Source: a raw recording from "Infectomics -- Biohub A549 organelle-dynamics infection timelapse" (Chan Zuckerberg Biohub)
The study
Live A549 human lung adenocarcinoma cells carrying fluorescent reporters are imaged in 3D over time on Mantis, a correlative label-free and light-sheet microscope, under three conditions: uninfected, dengue virus (MOI 5) and Zika virus (MOI 5), with 81 fields filmed per condition.

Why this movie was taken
It is one field of the uninfected control well, B2 (no virus or vehicle added), for comparison with the infected wells B3 and B4. It was not chosen for what it shows and may be uneventful. Left panel: fluorescence, green = CAAX-mScarlet (plasma membrane), magenta = H2B-IFP (nucleus). Right panel: label-free phase of the same field, one plane. 0.260 µm per pixel. 11 frames, 120 min apart, from 5 h to 25 h after the other wells were infected (taking the archive's hours post perturbation as the first frame). Fluorescence is a projection that may not span the cells' whole depth, shown with gamma 0.7 and fixed contrast; the brightest parts can saturate. Bleaching, drift and focus are not corrected. No channel reports infection. Fields of one well can overlap, so they are not independent replicates.

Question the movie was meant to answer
How do the shape, arrangement, number and nuclei of uninfected A549 cells behave over these 20 h, as a baseline for the infected wells?

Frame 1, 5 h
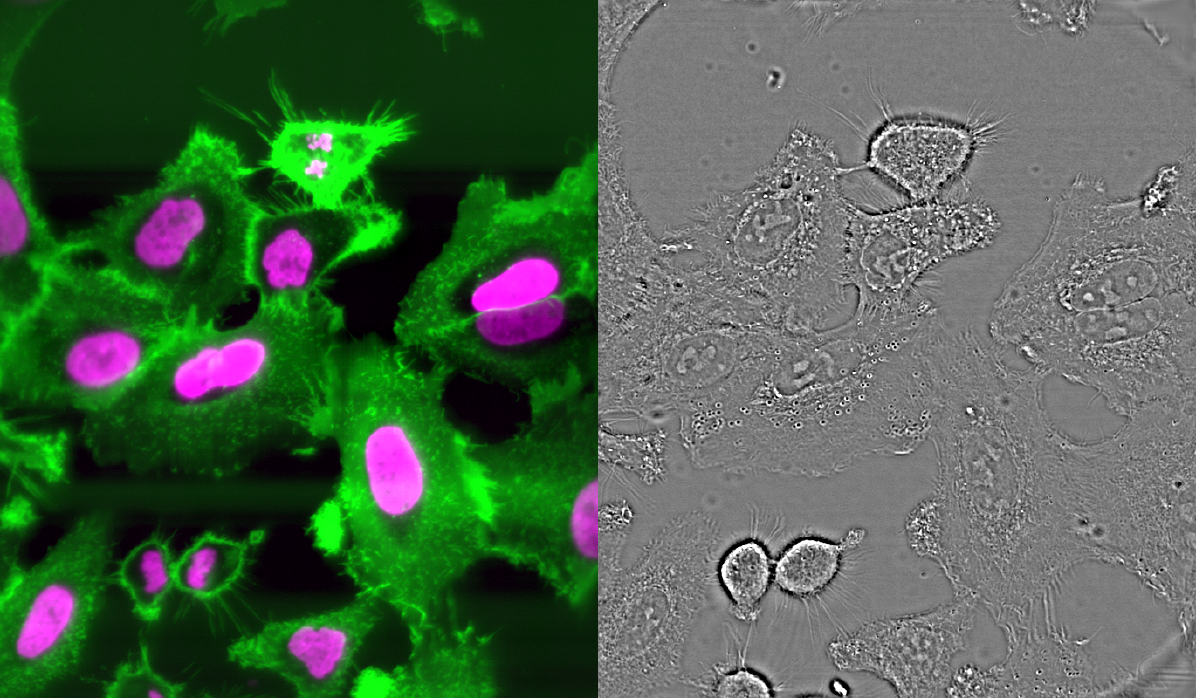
A549 cells are an adenocarcinoma line derived from alveolar type II-like epithelium. They normally spread on the substrate, migrate, make loose contacts and divide roughly once a day. CAAX-mScarlet, a lipid-anchored probe, marks the plasma membrane and its protrusions, while H2B-IFP sits in nucleosomes and so reports nuclear shape and chromatin condensation. This uninfected well sets the baseline of division, motility and death against which dengue or Zika effects can be judged.

The population is subconfluent and proliferating. Most cells are in interphase: flat, with smooth oval nuclei, nucleoli visible in phase, and free edges facing open substrate. One pair is finishing division, its two small rounded daughters abutting, each with compact, bar-like chromatin, and still tethered by fine retraction fibres that probably guide respreading. Just below, a third cell, cut by the lower edge, is also rounded and fibre-tethered with a compact sliver of H2B, so it is probably in mitosis too. Above, another rounded cell holds two separate, ragged chromatin clumps. This fits anaphase, but the irregular clumps could also mean faulty segregation or early death; the next frame should help.

Nuclei already vary without virus: one is bilobed, and two lie pressed together on the right. Their unequal H2B signal and the line between them favour two apposed cells over one binucleate cell. Round vesicles, possibly lipid droplets or lamellar-type bodies, crowd one central cell.

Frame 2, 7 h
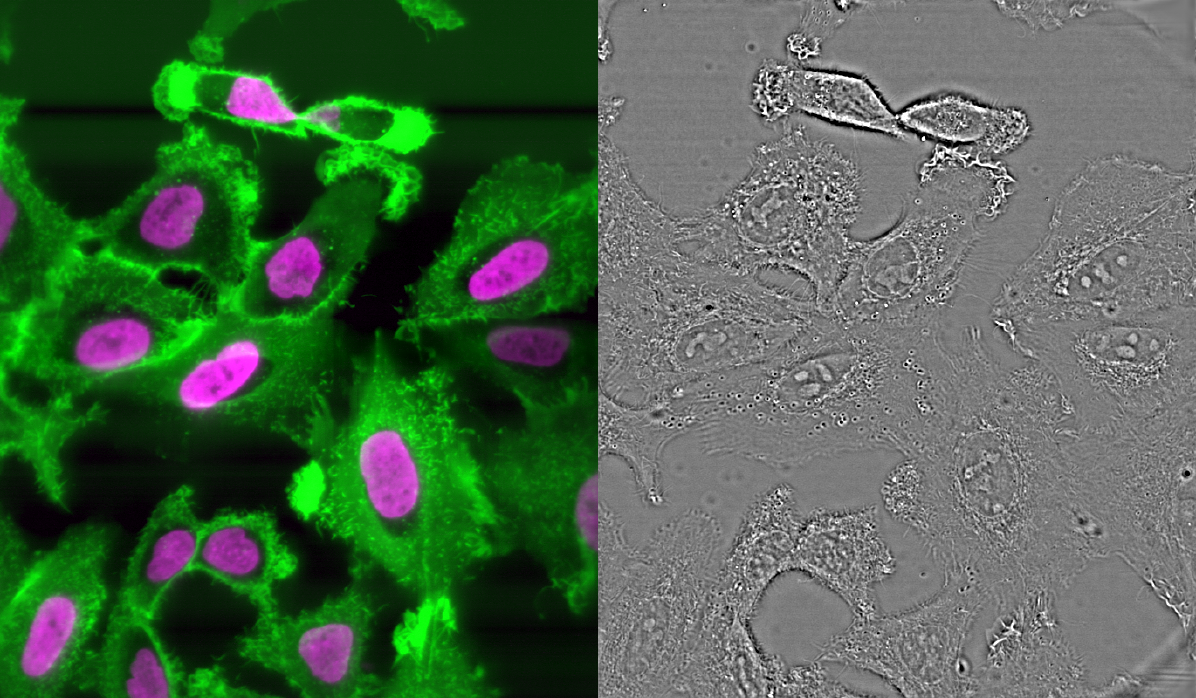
The rounded upper cell is trying to split in two, which makes early death unlikely, but its chromatin has probably not separated cleanly. Its two halves are elongating in opposite directions, each with a membrane-rich outer end, and remain joined by a narrow waist. H2B tapers into that waist from both sides and is very unequal: the smaller, fainter body carries only about a tenth of the total signal. The ragged clumps seen earlier make a chromatin bridge with unequal segregation plausible, although nuclei simply drawn toward the midbody could look similar in projection.

The lower pair has completed a more ordinary mitotic exit. Both daughters have flattened and their chromatin has decondensed into smooth, similar-sized oval nuclei within two hours, as adhesion and spreading resumed. The rounded cell at the lower edge has flattened as well and now shows an interphase nucleus there.

The two pressed nuclei on the right have moved apart with a membrane border between them, confirming separate cells. The cell beneath the dividing pair has pushed a broad lamella with a ruffled front into open space, consistent with actin-driven migration. The bilobed nucleus persists, so it is not a brief mitotic shape.

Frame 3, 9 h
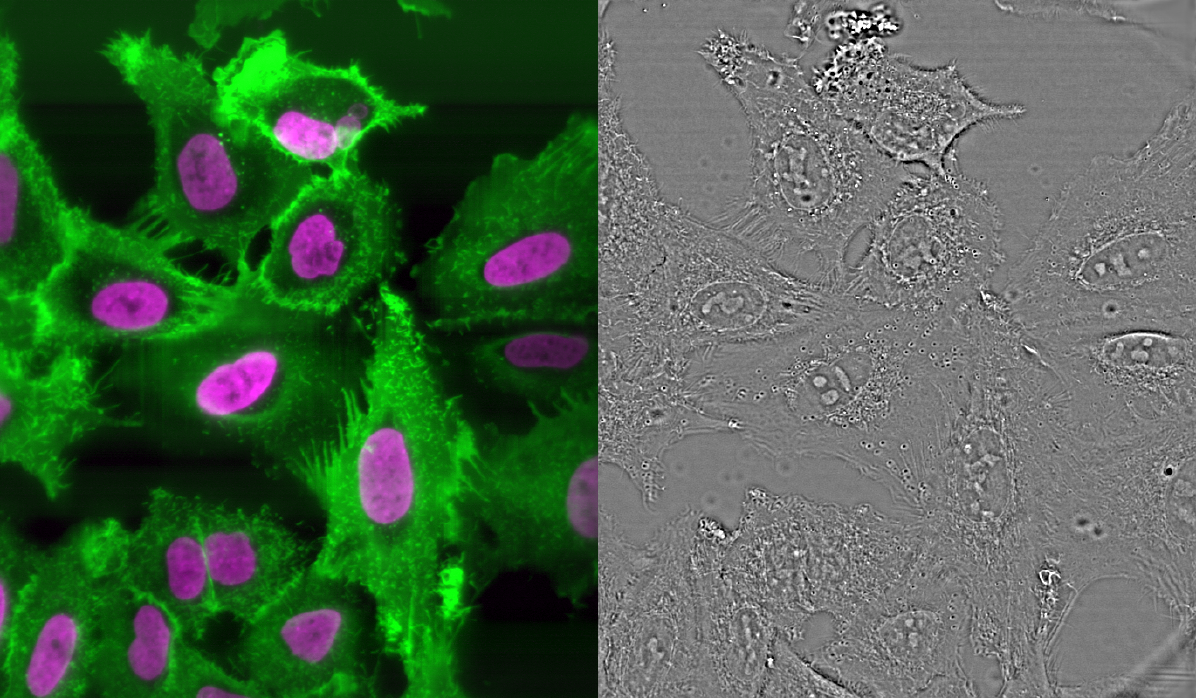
The upper mitosis probably failed at its last step. The two halves joined by a waist at 7 h are now a single membrane outline holding one large nucleus and, beside it, two small, faint, rounded H2B bodies. Their summed H2B matches the total of the two halves at 7 h, so little chromatin can have left with an unseen sister. Chromatin caught in the waist may therefore have blocked abscission until the furrow regressed, a known outcome of unresolved chromatin bridges in other human cells [PMC8699595]. A sister carrying almost no chromatin could still have crawled away within the two-hour gap. Either way, missegregation occurs here without virus.

Its neighbours are repolarising. The cell just below has withdrawn its broad lamella and become compact, with an indented nucleus, while the cell to its left has extended a ruffle-tipped protrusion into open space. The large strongly CAAX-positive cell right of centre has narrowed into a spindle, leaving retraction fibres where its edge pulled back. The lower daughters have spread further but remain side by side, with a membrane border between them.

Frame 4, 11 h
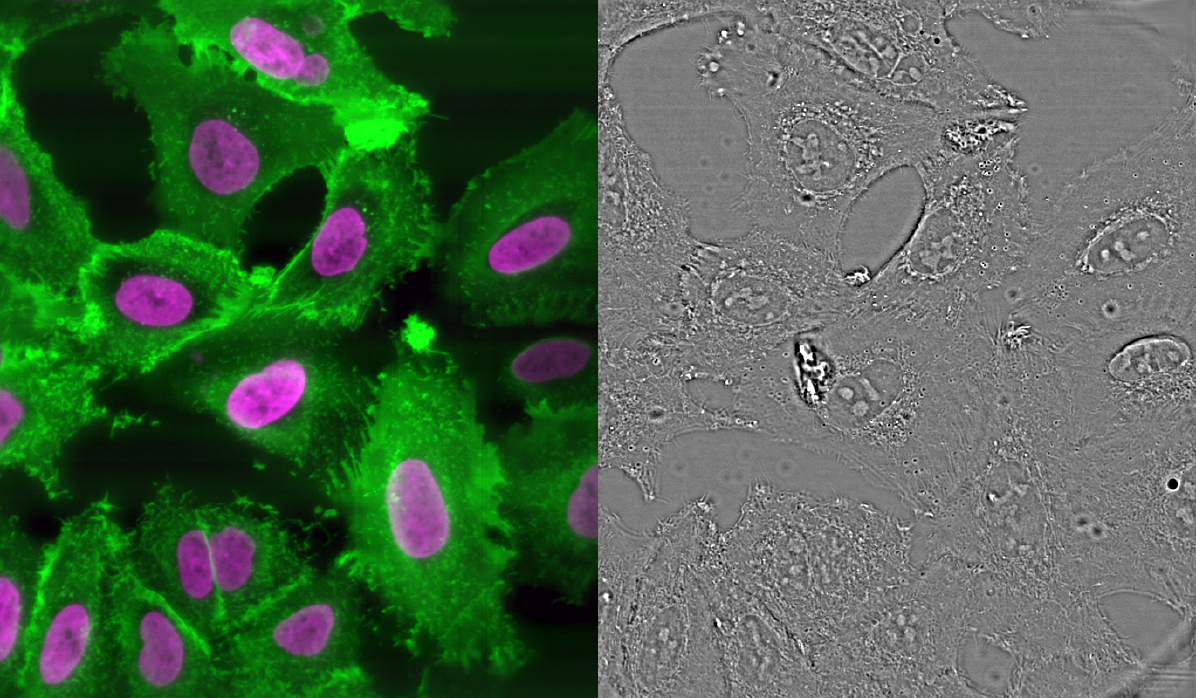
The cell with the probable failed division has survived and re-entered a flat, migratory interphase. It has spread toward the upper edge of the field, carrying its large nucleus with a smaller H2B-positive body pressed against it and a fainter one nearby. Phase shows a sharp rim around the larger body and nucleolus-like structure inside it, so it has been rebuilt as a small extra nucleus, and this is lasting missegregation rather than a passing mitotic shape. No separate sister has emerged and the cell's total H2B has not fallen, which favours furrow regression.

Around it, cells are crawling and remodelling contacts. The cell below has elongated, and a gap now separates most of its side from the flattened cell to its left; its nuclear indentation persists but is shallower, consistent with reduced deformation as it spreads. The spindle cell right of centre has shortened its upper tail into a compact, membrane-rich knob and broadened its body, probably through actomyosin-driven retraction.

The lower daughters still share a sharp membrane border, and no new mitosis is visible.

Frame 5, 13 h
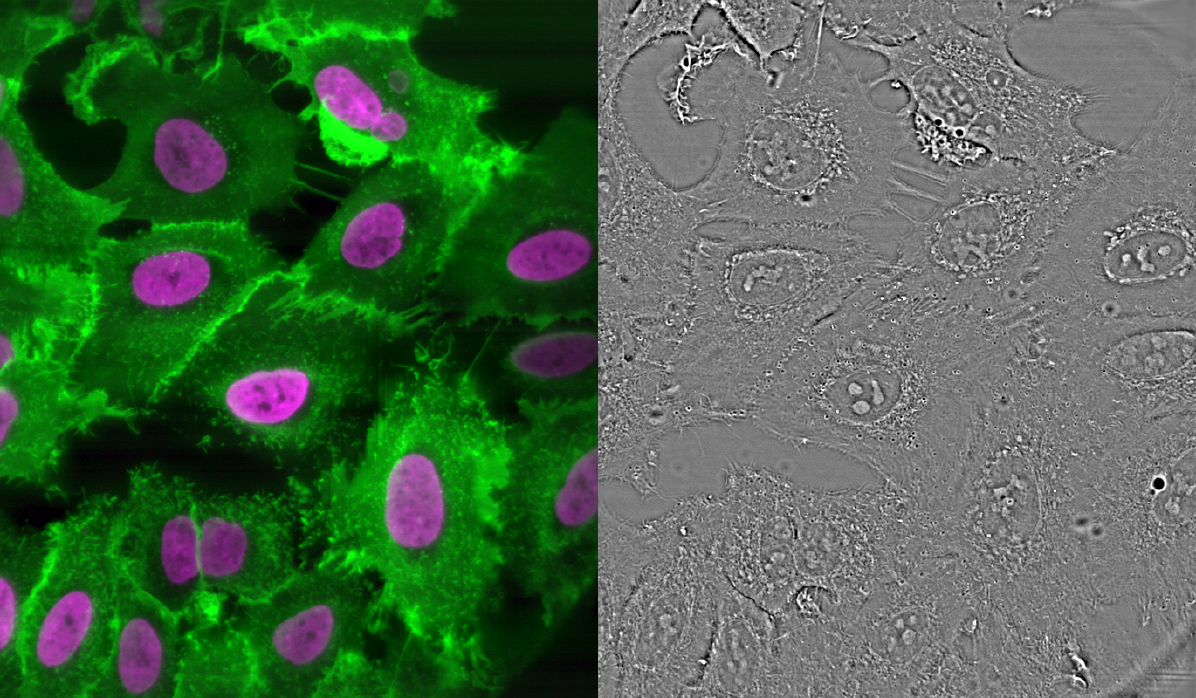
The sheet is trading contacts as its cells crawl. The cell with the notched nucleus has broadened, and the rounded gap on its left has been reshaped. It has pulled apart from the large flat cell above left, leaving several thin, taut membrane strands spanning the space; these are probably retraction fibres holding on at old adhesion sites. On its lower left, two neighbours now meet along a long, nearly straight, CAAX-rich border, which suggests a lengthened or overlapping contact.

The cell with the probable failed division stays well spread, with its smaller H2B body still touching the large nucleus and the fainter one lying apart. Eight hours after the abnormal mitosis was first seen, both look stable. The touching body is about 10 µm across and holds nearly a fifth of the cell's H2B, about a third of the main nucleus's area, so it is a small second nucleus rather than a classic micronucleus (usually 1/5 to 1/20 of a nucleus [PMC8371933]). The detached one, about 6 µm across, fits a micronucleus. The membrane-rich fold at the cell's edge now lies beside the nucleus, with vesicles in phase, possibly ruffling with macropinocytosis.

The spindle cell's knob has dispersed into fine, curled strands. The lower daughters remain paired, and no new mitosis or death is evident.

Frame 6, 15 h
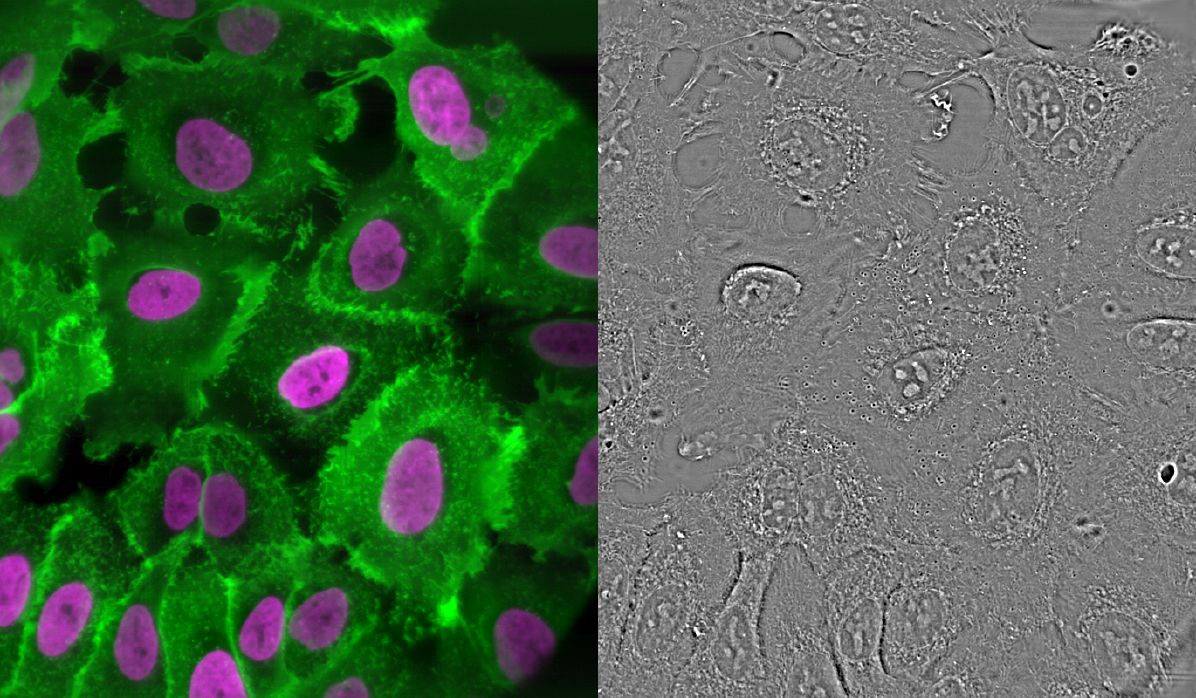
The cells are closing gaps as they migrate, and the lower field is becoming more crowded. The lower daughters have moved upward by about 12 µm, still paired, while extra interphase nuclei now lie around and below them. Immigration from outside the field is the likelier source, since no mitosis was caught, though two hours could hide one. The large gap at upper left has become several small, round-edged holes, consistent with lamellae spreading across it, and an interphase nucleus has come into view at the upper edge.

The straight CAAX-rich border has become a broad, fringed band, favouring overlapping, ruffling lamellae over a stable junction. Contacts are also being lost: the cell with the probable failed division has crawled to the right, and the taut strands below it have gone.

That cell's membrane fold has disappeared, so it was transient, but its extra H2B bodies persist. In phase both remain rounded, sharply rimmed compartments with internal structure, as expected of chromatin held inside its own nuclear envelope. The former spindle cell has spread into a rounder shape. No death is evident.

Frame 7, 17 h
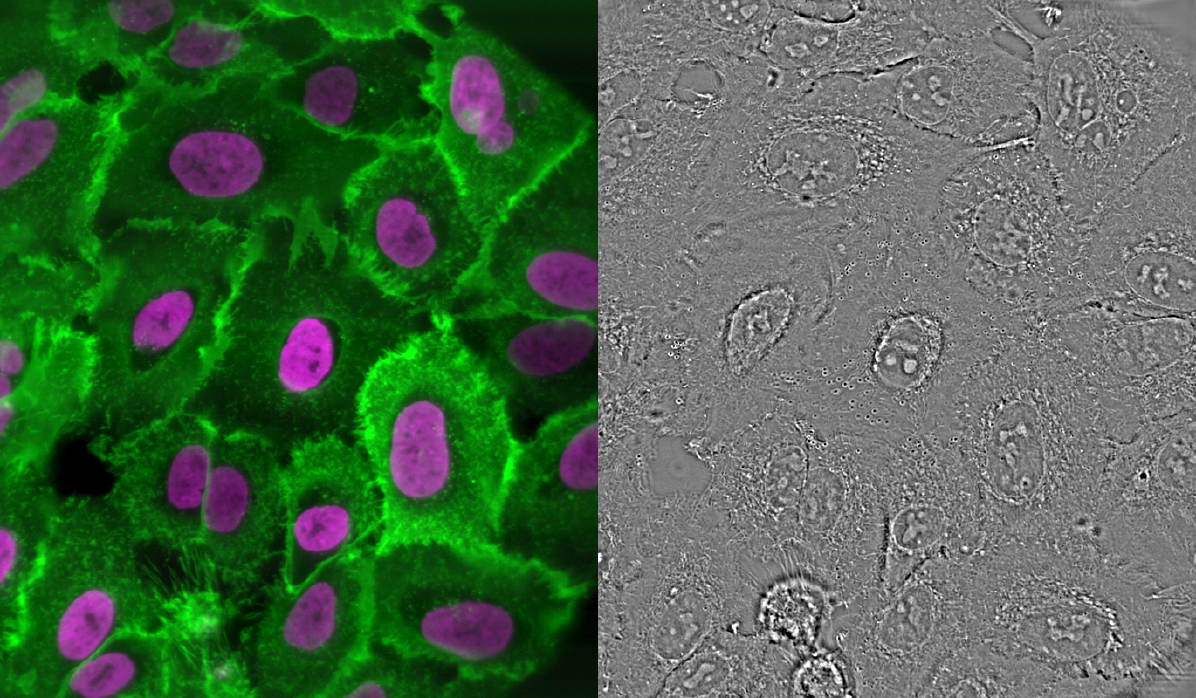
The cells are closing the sheet by crawling into its remaining space. The small holes at upper left have largely sealed, and an interphase cell now fills the gap beside the cell with the probable failed division. It is probably the cell whose nucleus lay at the upper edge at 15 h, matched by its four nucleoli and weak H2B, in which case it crawled nearly 30 µm inward in two hours. Below, a cell has pushed up between the lower daughters and the large, strongly CAAX-positive cell, with a broad fringed front and a tapered rear. That large cell has elongated, and its lower side is now concave where its neighbour has spread.

At the lower edge, phase shows two adjoining rounded, granular bodies where flat cells lay. CAAX-mScarlet marks fibres radiating from the upper one, so it probably rounded up while still tethered to old adhesions. Its H2B is faint and hazy. Mitosis or early death could explain this, because the projection may miss chromatin in a tall cell.

The extra H2B bodies persist, and the lower daughters still share a membrane border.

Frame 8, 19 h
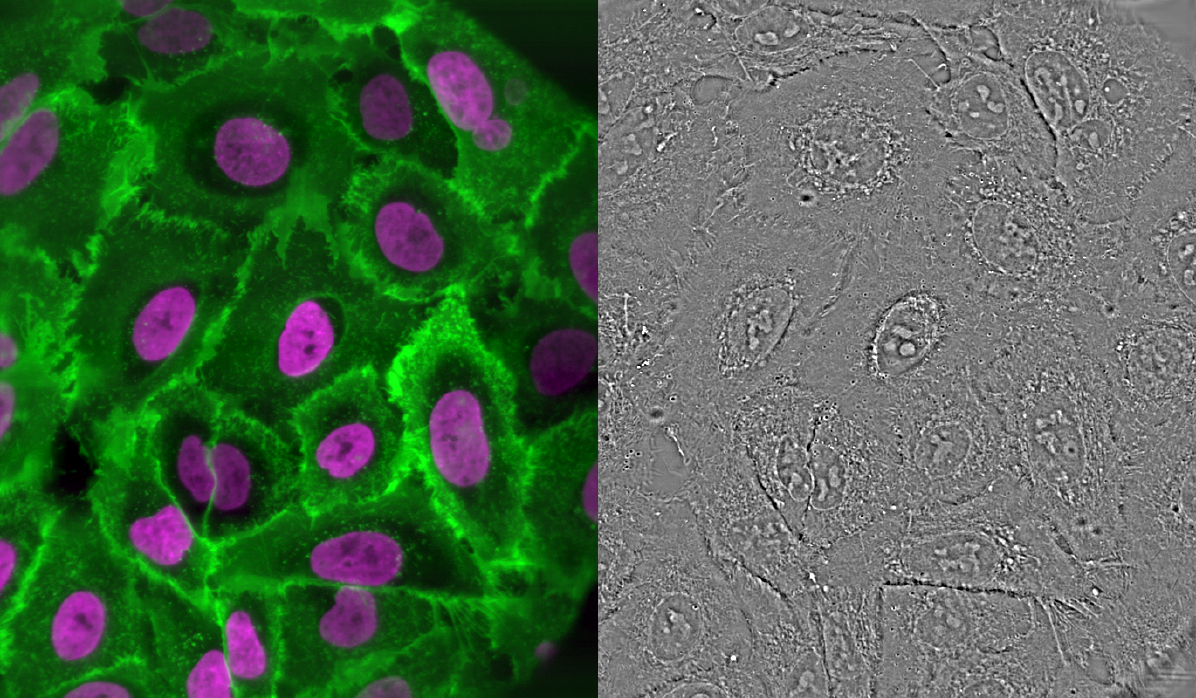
The rounded pair at the lower edge most likely was completing mitosis. Both bodies have flattened without leaving visible debris, and two closely paired interphase nuclei with similar, strong H2B now lie there across a membrane border. Renewed adhesion after division would explain this, and the faint H2B at 17 h probably reflected tall cells outside the projection. A third strongly H2B-positive nucleus has appeared just above them; one division would not account for it, so it probably crawled in or came from a division that was missed. Two hours is too long to match daughters to nuclei, and loss of a dying cell with immigration by neighbours cannot be excluded.

Crowding is probably now deforming nuclei. The earlier lower daughters remain separated by membrane, but their border has become wavy and the left nucleus narrower and indented. Below, the cell with a horizontally elongated nucleus has apparently crawled inward, trailing a tapered rear with retraction fibres; the nucleus beneath its straight edge is notched, suggesting compression. The wedge-shaped cell has lost its tapered rear and spread.

The extra H2B bodies persist.

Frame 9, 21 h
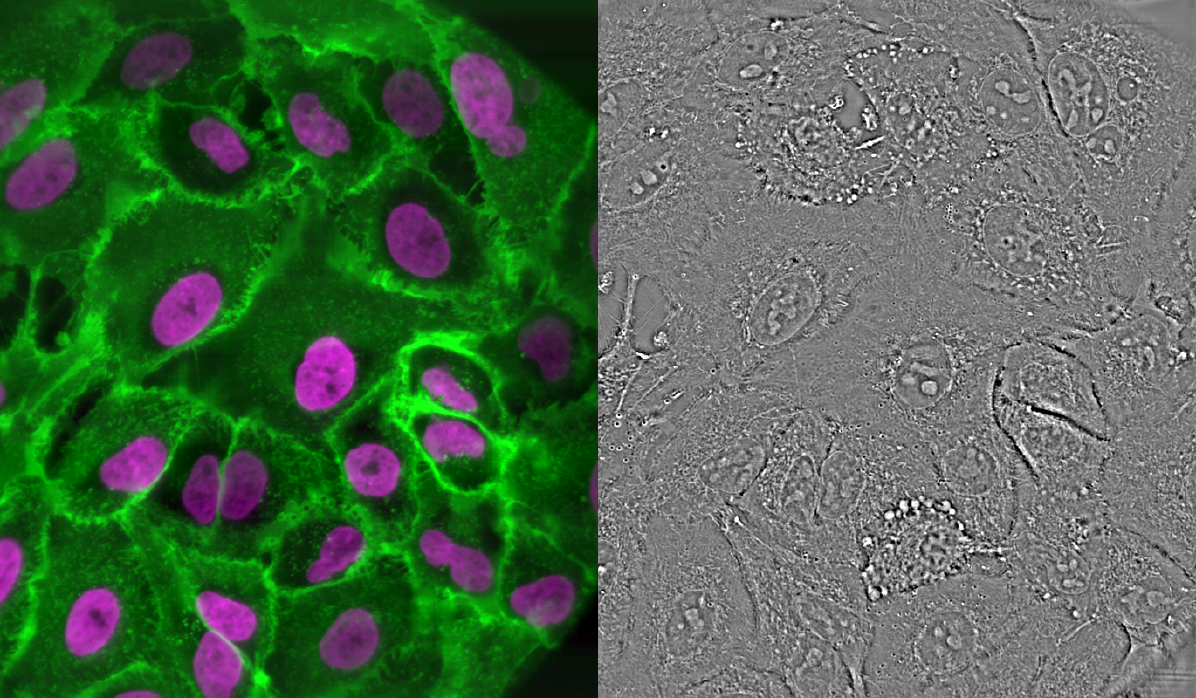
Three cells have probably divided within these two hours, making proliferation a clear source of the crowding alongside migration. The large flat cell at the top has been replaced by two smaller nuclei on either side of a gap; phase shows vesicle-crowded daughters still respreading. The strongly CAAX-positive cell on the right is now two compact, sharply outlined cells with small, closely apposed nuclei. The cell with the horizontally elongated nucleus has apparently given rise to two widely separated cells with small, lobed nuclei. One remains compact in phase, with round, bright vesicles or blebs along its rim, but its intact H2B favours incomplete respreading over death. Mitosis itself fell between frames.

The straight edge has gone and the notched nucleus beneath is now oval, supporting compression by the cell that rounded up. The older lower daughters also share a straighter border, and the left nucleus has lost its indentation. The putative micronuclei persist, while a strand-crossed gap has opened at the left edge.

